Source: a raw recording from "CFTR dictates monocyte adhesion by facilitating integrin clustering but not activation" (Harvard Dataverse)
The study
The authors ask how CFTR, the channel mutated in cystic fibrosis, affects monocyte adhesion and the integrins involved. In this assay, monocytes are filmed in a flow chamber, described in the paper as coated with P-selectin and ICAM-1, with or without the chemokine CCL2 and with 0, 10 or 50 µM CFTR inhibitor.

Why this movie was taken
It is one of many fields recorded to compare these conditions; this one has CCL2 and 50 µM inhibitor (compound and timing not recorded). 'Adherence' names the assay, not each cell's behaviour. Cell source is not recorded for this assay; other folders use human blood monocytes. Single-panel greyscale transmitted light with DIC-like relief; no fluorescence, so integrins cannot be seen. Dark bands at top and bottom appear to be channel walls. Flow is inferred to run right to left; shear stress and time since flow began are unknown. No addition during filming is recorded. 30 raw frames, 0.1 s apart (inferred), 0 to 2.9 s; about 0.97 µm per pixel (inferred). Fixed contrast, no registration or shading correction. Cell density varies between fields, and the clip is too short to show long-term behaviour.

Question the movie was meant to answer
How do monocytes given CCL2 and 50 µM CFTR inhibitor behave on the coated surface under flow: which move, how, and which stay in place?

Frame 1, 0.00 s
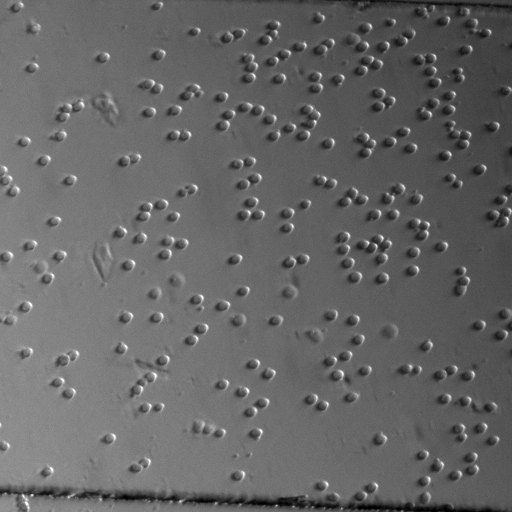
Monocytes lie on a floor built to mimic inflamed endothelium, where flow pushes against adhesive bonds. In leukocytes generally, P-selectin catches PSGL-1 on the cell's microvilli through bonds that form and break quickly, so the cell rolls. CCL2, acting through CCR2, can then signal to β2 integrins such as LFA-1 and Mac-1, which extend, cluster, grip ICAM-1 and stop the cell. Firm arrest normally comes before spreading and crawling. Other work reports that monocytes lacking CFTR cluster their integrins poorly although activation is normal, and adhere less (PMC13685610), so weaker arrest would be the expected inhibitor effect. The balance between moving and held cells is the readout, although only comparison with other conditions could assign an effect to CFTR.

At the start, about 230 cells populate the channel, singly or in pairs and short clusters, more densely toward the presumed upstream side. Nearly all are round with crisp relief, so they sit at or near the coated surface and have not flattened. A few carry small bumps, perhaps blebs or attached fragments. Two flattened, irregular bodies toward the downstream side may be spread cells or remnants, and several paler, blurred discs are probably cells out of the focal plane or flattened. Roundness fits both rolling and recent arrest, so one frame cannot show which cells are bound.

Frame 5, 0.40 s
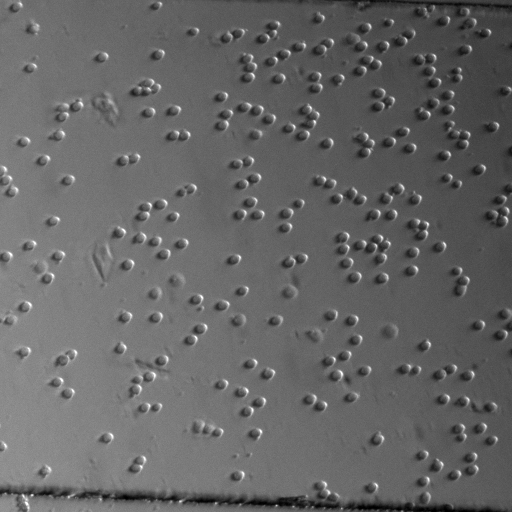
Most monocytes are held at the surface but still creep downstream, typically by just under a tenth of a cell diameter in 0.4 s, or about 2 µm/s. The flattened bodies stay put, so this is real cell movement. It fits slow rolling on rapidly exchanging, probably P-selectin, bonds, though rotation is hard to resolve in so short a step. Other round cells barely move, which may be integrin arrest or a brief pause.

A few cells break away. Two touching cells with a small attached body release between 0.1 and 0.3 s, travel about four diameters and stop against a downstream pair, forming a compact cluster. Near the lower wall another cell makes a similar jump and ends beside other cells. Held neighbours probably obstruct or catch them, and PSGL-1 binding leukocyte L-selectin is one possible link. Elsewhere a single cell jumps about a diameter, then slows, while another in open space slips about one and a half diameters between 0.3 and 0.4 s. That last cell softens briefly but stays at the surface, so it has lost most of its hold without lifting away.

The pale discs stay fixed under flow, so they are more likely attached, perhaps flattened, cells than suspended ones.

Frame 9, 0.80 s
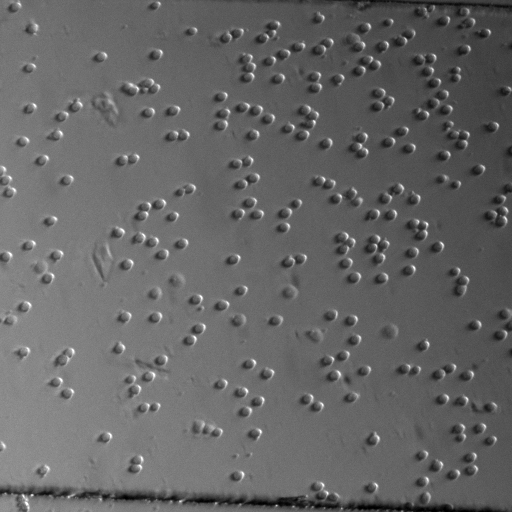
While nearly all the monocytes keep up a slow, tethered creep, a handful let go briefly, and two of these now show that the coated surface can regain a released cell without a neighbour's help. One, which slipped just before, settles within a fraction of a diameter and is sharp and steady in open space by 0.5 s. The other leaves a small upstream group, covers most of its three-diameter path within about 0.1 s, then holds in open space from 0.6 s. These abrupt stops probably reflect new bonds, perhaps P-selectin with PSGL-1, so neighbours may assist capture but are not required.

Contacts between cells also give way and re-form. One cell jumps about a diameter into a downstream pair, making a trio, while another slips past its two partners and settles on their downstream side, still touching them. The compact four-cell cluster loosens as its downstream members shift and blur, and two other cells blur as they begin to move at 0.8 s.

Some cells scarcely move. None visibly spreads, though 0.4 s is too short to judge stable integrin arrest.

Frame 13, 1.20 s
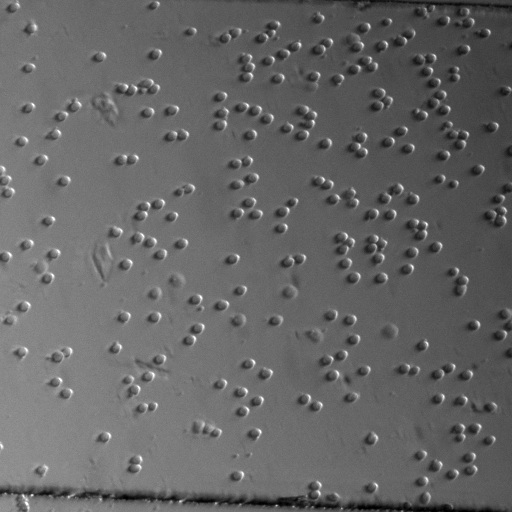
Most monocytes advance by smooth creep, and the few that slip usually regain a hold within about a diameter. One cell in a mid-channel trio, blurred at 0.8 s, shifts only about a third of a diameter and is crisp again by 0.9 s, so that blur marked a brief step, not detachment. The loosening four-cell cluster resolves, its leading cell ending just downstream but still beside its neighbours. Other members of small groups slip roughly half a diameter or less.

Such small slips fit rupture of a few load-bearing rear bonds, with remaining or new P-selectin bonds limiting each step, although neighbours may also brake cells. In neutrophils rolling on P-selectin, breakage of a single rear tether makes the cell jump forward in just this way (PMC4928115); tethers are not resolved here. At 1.2 s one cell fails completely: the lower member of a touching pair fades to a smear, and a faint trail about nine diameters long runs downstream from it, so the free stream is carrying it off. Its partner stays sharp, so the two were bound independently.

Some cells hardly move, still round, so firm arrest remains unproven.

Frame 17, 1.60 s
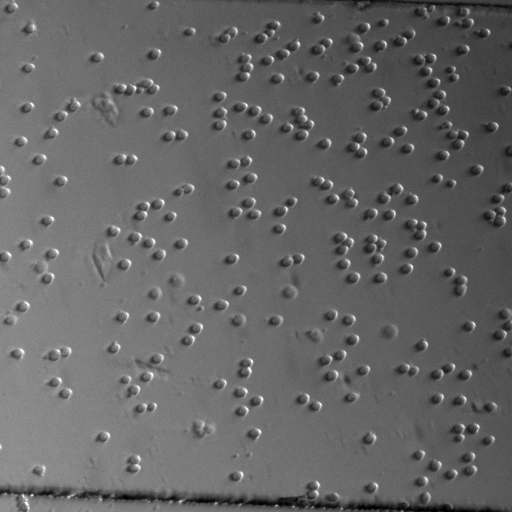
Downstream monocytes keep breaking the fall of cells that lose their hold, though not every released cell is regained. One cell in the lower half of the channel leaves its site, is a smear at 1.3 s, and by 1.4 s rests against its nearest downstream neighbour, almost two diameters away. That neighbour only creeps on, so its own bonds probably absorb the impact. In the mid-channel cluster, one member blurs at 1.4 to 1.5 s and refocuses about a diameter downstream, wedged between cells that stayed or shifted slightly. Near the lower wall, a round cell slips in against two pale bodies that hold fast, supporting the view that these are firmly attached.

The cell smeared at 1.2 s is lost: at 1.3 s its faint trail continues to the downstream edge of the view, while its former partner remains. It covers at least some twenty diameters in 0.1 s, roughly 2 mm/s or nearly a thousand times the creep, which shows how strongly surface bonds normally brake these cells.

Most cells still creep by just under a tenth of a diameter and a few hardly move, consistent with slow rolling alongside possible arrest. None visibly spreads.

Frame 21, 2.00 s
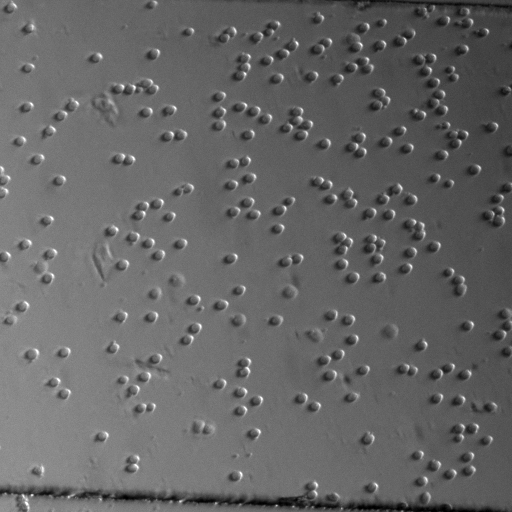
Release and capture now follow in sequence: as one monocyte regains a hold, the next cell downstream loses its own. In the lower half of the channel, the downstream member of a touching pair breaks away around 1.7 s, travels about two diameters and is held by 1.8 s. A fragment attached to it swings from its downstream side to its flank, so the cell turned as it moved. The single cell ahead blurs at 1.8 s and is gone by 1.9 s. A glancing collision could have ruptured that cell's bonds, but no contact is resolved, so independent release remains possible; it lay close to the edge of the view and may simply have slipped out of sight. The newly held cell stays put in open space, again suggesting fresh bonds to the coating. Its former partner only creeps.

The round cell lodged against the two pale bodies near the lower wall is torn away by 1.7 s, leaving a faint downstream trail, so contact with firmly attached neighbours held it for only about 0.3 s.

Elsewhere, creep of up to a fifth of a diameter continues beside nearly motionless cells. No visible spreading helps identify which are integrin-arrested.

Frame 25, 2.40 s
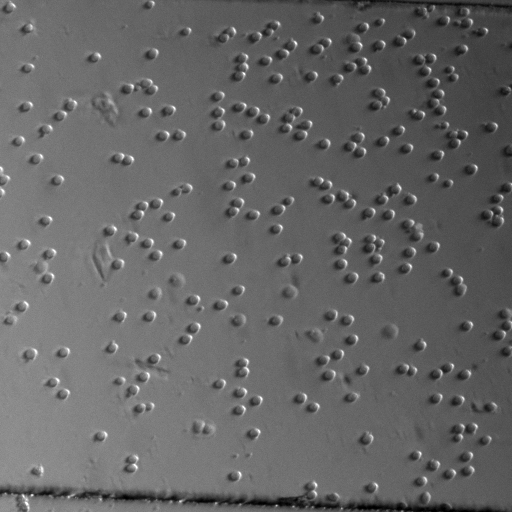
The monocytes show both ways of advancing side by side: gradual rolling and sudden slips. In the mid-channel cluster, one cell moves steadily past its neighbours, covering about two-thirds of a diameter in 0.4 s without blurring, as expected if bonds break at its rear while new ones form ahead. Nearby, one cell of a trio smears at 2.3 s, then is sharp again at 2.4 s, nearly a diameter downstream and touching a partner that barely moved. That partner's hold probably helped to stop it.

Capture still fails sometimes. The leading cell of the four-cell row just upstream of a flattened body, one of the two cells that broke away together at 0.1 to 0.3 s, lets go at 2.1 s; its faint trail reaches the downstream edge of the view, so it is swept off while the three behind it remain. Its regained hold had therefore lasted less than two seconds. Elsewhere the downstream member of a pair pulls ahead by less than half a diameter, and one trio member blurs at 2.4 s, its outcome not yet known.

Most cells creep slightly or stay put, still round. The unmoving ones may be integrin-arrested or merely between steps.

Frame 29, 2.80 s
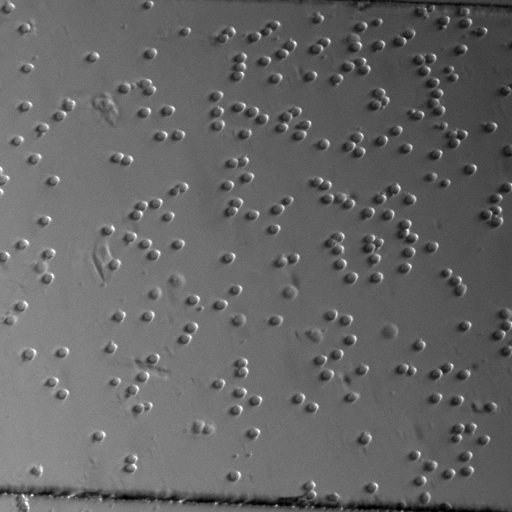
The monocytes that lose their hold this time are regained within their own small groups, which fits the idea that closely spaced adherent cells can limit loss under flow. The trio member that was blurred at 2.4 s is sharp by 2.5 s, wedged between its two partners. In a neighbouring trio, the upstream cell smears across its partners at 2.6 s and by 2.7 s sits on their downstream side, having moved nearly one and a half diameters. The partners barely shift, so their own bonds hold while the passing cell re-forms contacts, either with them or with the coating. It may have squeezed between them or passed over them.

Two more cells, in a mid-channel chain and a touching pair, blur at 2.8 s with unknown outcomes. Some single cells toward the downstream side creep up to 0.4 of a diameter without a distinct jump, so their bonds turn over faster rather than failing together, while most cells creep less and some hardly move. Round cells remain round, so across the clip transient adhesion is clear but stable integrin arrest, or any inhibitor effect, is not established.

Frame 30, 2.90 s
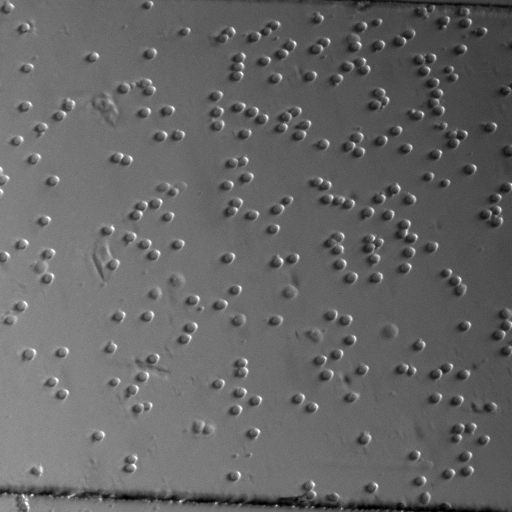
The last failures of adhesion show both fates of a released monocyte: quick recapture and escape. The upper cell of a downstream pair appears faintly at both its old site and a new one between one and a half and two diameters downstream, past a partner that barely moves. It probably jumped and stopped within one exposure, so the hop took under 0.1 s; earlier blurs that ended in sharp cells likewise record fast steps rather than lift-off.

The two cells blurred at 2.8 s have been held again. One settles under half a diameter ahead, separated from its partner, so contact with the coating probably sufficed; the other stays wedged in its chain.

Near the lower wall, an upstream cell leaves its site, and a faint trail about ten diameters long runs downstream from it. Within one frame it has joined the free stream, so too few bonds remained to slow it; whether it is caught further on lies beyond the clip.

Most others creep minimally and stay round. Slow rolling with slips is clear, but integrin arrest and any inhibitor effect cannot be judged from this field alone.

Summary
Flow pulls the monocytes along a floor where short-lived bonds, probably P-selectin with PSGL-1, slow them; chemokine-activated integrins could add firmer grips on ICAM-1. From 0 to 2.9 s most cells creep downstream smoothly at about 2.5 µm/s, commonly by half to one diameter in total, as expected if rear bonds break while new ones form ahead. When too few bonds hold, a cell slips or breaks free. A pair released at 0.1–0.3 s stops against downstream cells; single cells regain a hold in open space by 0.5, 0.6 and 1.8 s and remain held to the end. Another cell is stopped beside a neighbour at 1.4 s, and one crosses its partners by 2.7 s. Others are carried off at about 1.2–1.3, 1.7, 2.1 and 2.9 s, leaving faint trails, at roughly 2 mm/s in the first case; one more leaves view at 1.9 s. The cell lost at 2.1 s was one of the pair recaptured at 0.3 s. Meanwhile some round cells, the pale discs and the flattened bodies hold position throughout. No round cell visibly spreads.

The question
The movie answers this largely for movement, not for cause. Of 186 round cells followed throughout, about nine in ten creep; a minority add sudden slips or releases (0.1–0.4, 0.5–0.6, 1.3–1.4, 1.7–1.8 and 2.6–2.9 s), and a few are lost. Seventeen (9%) move less than 1 µm in 2.9 s, and few cells fall between them and the creepers, so they form a distinct held class. They are the best candidates for firm arrest, but 2.9 s is short and integrins are not visible. Bumps or fragments shift around several creeping cells and their inner texture changes, while motionless cells keep theirs; this supports rolling, although rotation is not measured cell by cell. In single fields of the same day the held share is 17% in two more with CCL2 and inhibitor, 9 and 17% with neither, and 2% with inhibitor alone. These ranges overlap and the fields are few, so no behaviour can be attributed to the inhibitor or CCL2.

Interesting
First, held cells seem to stop released ones (0.3, 1.4 s), but the hold can be brief: one cell lodged against pale bodies lasts about 0.3 s. Neighbours might capture through L-selectin and PSGL-1, or simply obstruct or slow local flow. The stops are clear but their cause is not; open-space captures show neighbours are unnecessary. Test by varying density and blocking L-selectin.

Second, the motionless round cells have on average slightly softer relief than creeping cells, though some are fully crisp. They may be flattening after integrin arrest, or be damaged or stuck nonspecifically. Fairly sure of the association, unsure of its meaning. Test with interference reflection microscopy, a viability dye and β2-integrin blockade.

Third, faint trails show cells or similar particles crossing in the free stream, yet none is seen to join the surface; the held cells that appear at new sites had just let go nearby or entered along the floor. Stream cells may pass too high or too fast to tether, so the attached population may date from earlier, perhaps gentler, loading. Moderate confidence, as height is unknown and the clip is short. Test by filming from the start of perfusion at several shear stresses.

